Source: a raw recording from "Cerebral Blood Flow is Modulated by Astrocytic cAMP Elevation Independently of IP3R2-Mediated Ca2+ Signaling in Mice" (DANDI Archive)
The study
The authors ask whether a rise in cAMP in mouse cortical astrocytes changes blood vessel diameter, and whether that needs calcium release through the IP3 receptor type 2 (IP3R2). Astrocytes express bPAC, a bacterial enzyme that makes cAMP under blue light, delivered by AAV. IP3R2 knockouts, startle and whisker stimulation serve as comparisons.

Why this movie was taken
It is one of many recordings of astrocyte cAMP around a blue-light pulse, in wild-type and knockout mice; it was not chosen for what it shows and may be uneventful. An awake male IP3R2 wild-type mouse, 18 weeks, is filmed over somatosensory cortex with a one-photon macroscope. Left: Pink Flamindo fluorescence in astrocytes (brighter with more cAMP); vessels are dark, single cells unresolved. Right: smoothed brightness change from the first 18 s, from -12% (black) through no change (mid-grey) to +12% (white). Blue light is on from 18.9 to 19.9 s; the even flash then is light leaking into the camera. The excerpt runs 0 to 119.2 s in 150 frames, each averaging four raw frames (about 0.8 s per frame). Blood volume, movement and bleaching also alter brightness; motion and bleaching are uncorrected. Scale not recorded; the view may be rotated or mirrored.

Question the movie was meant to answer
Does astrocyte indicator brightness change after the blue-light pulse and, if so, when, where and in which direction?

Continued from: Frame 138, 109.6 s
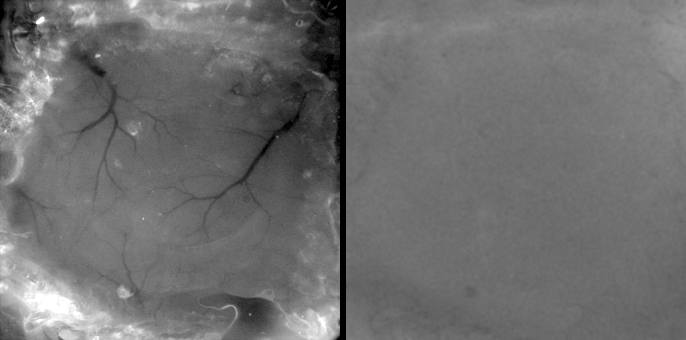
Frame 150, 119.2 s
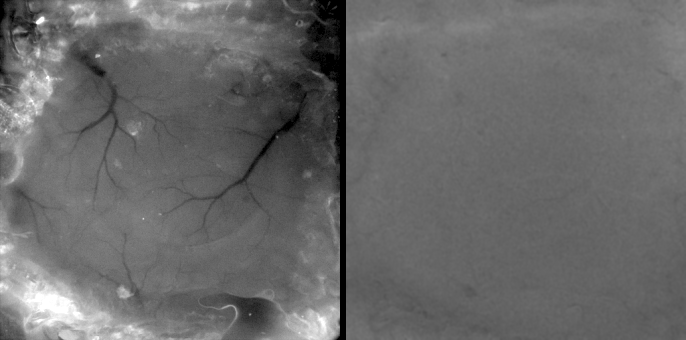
The stimulated astrocytes show almost no remaining excess cAMP about 99 s after the light. The central patches have all but gone, the brightest keeping less than a tenth of its peak contrast with nearby tissue, and the central cortex slips from about 1.5% to about 2.3% below baseline. Near-resting cAMP plus bleaching is the simplest reading.

The remaining unevenness runs across the window rather than outward from the stimulated centre. One side and its rim are dimmest, nearly 3% below baseline, while the opposite margin, where the bright streak lies, is only about 0.7% below. A tilt, movement or focus shift, on top of bleaching, fits that better than a cAMP pattern.

Both large vessel trees turn pale at 112.8 s, largely lose this by 116.0 s, and pale more clearly at 116.8-117.6 s before reverting by 119.2 s. Blood content could fluctuate, but such quick reversals, with the window margin brightening too, favour movement or focus shift.

Overall, the recording supports a broad, centre-weighted Pink Flamindo rise of about 9-10%, probably from bPAC-made cAMP, then a slow return to baseline, without visible lasting change in vessel width.

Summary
Cortical astrocytes, whose endfeet wrap blood vessels, expressed bPAC, so blue light could make them produce cAMP without receptor activation. Pink Flamindo reported the pooled response. Before the light, fluorescence stayed within about 1% of baseline apart from an even rise of about 1.5% at 18.4 s, probably the first sliver of the pulse. The pulse at 18.9-19.9 s hid the astrocyte signal. By 20.8 s, in the dark, the central cortex was about 8% above baseline, and it climbed to 9-10% from 23.2 s. This late climb probably reflects bPAC still making cAMP. The signal stayed near its peak until about 32 s, fell to roughly 5% by 55-58 s, came within 1% of baseline by about 75 s and crossed it near 80 s, as expected if phosphodiesterases overtook synthesis. By 119.2 s the central patches were almost gone and the cortex lay about 2% below baseline, probably through bleaching. Vessel contrast deepened while the tissue was bright, then the vessel trees turned repeatedly pale late on, without a visible lasting change in width.

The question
Yes: indicator brightness rises after the pulse. The direction and time course are clear: the rise is present by 20.0-20.8 s, is near its maximum from about 23 to 32 s, is halved by 55-60 s and has almost gone by 75-85 s, with faint central patches lasting beyond 100 s. It is broad and strongest in the central cortex, with weaker change toward the window edge. Attribution to cAMP is likely but not proven. Growth after the light excludes lingering leak. In other work blue light alone raised Pink Flamindo little (PMC5544736), and a related sensor's light artefact faded within about 1 s (PMC11095934), so a light-altered indicator is a weak explanation for a rise lasting a minute, but there is no bPAC-free control here, and bleaching distorts the decay. One wild-type recording cannot test IP3R2 dependence. Most measured vessel widths stayed within about 3% during the response, which does not exclude smaller diameter changes.

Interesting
1. The brightest central patches fade in place rather than spreading (20.0-84.8 s). Each region may make and clear its own cAMP, with local differences set by bPAC expression or light dose. Confidence is moderate, since blur hides short-range spread. Mapping expression and illumination, then stimulating a small spot, would test this.

2. The signal outlasts a 1 s pulse by about a minute. Slow bPAC shut-off or limited phosphodiesterase capacity could set this; in neurons a bPAC-driven cAMP signal fell by half in about 10 s (PMC8522238), so shut-off alone may not explain it. Confidence is high for the duration, low for the cause. Phosphodiesterase inhibitors, graded pulses and indicator-only mice would separate them.

3. The right vessel trunk stays slightly darker than adjacent tissue for much of 28-60 s, and both trees repeatedly turn pale late on (83-85, 92-96, 99-103, 112.8 and 117 s). The dark phase weakens as the tissue fades, so indicator-free vessels in brighter tissue explain it more simply than dilation. The pale phases come with a brighter window margin, so movement or focus shift is favoured; a blood change is low confidence. Blue light can itself dilate arterioles in mice without light-sensitive proteins (PMC5290324), so a vascular test would need motion registration, a plasma dye for diameter, haemoglobin reflectance and a bPAC-free light control.

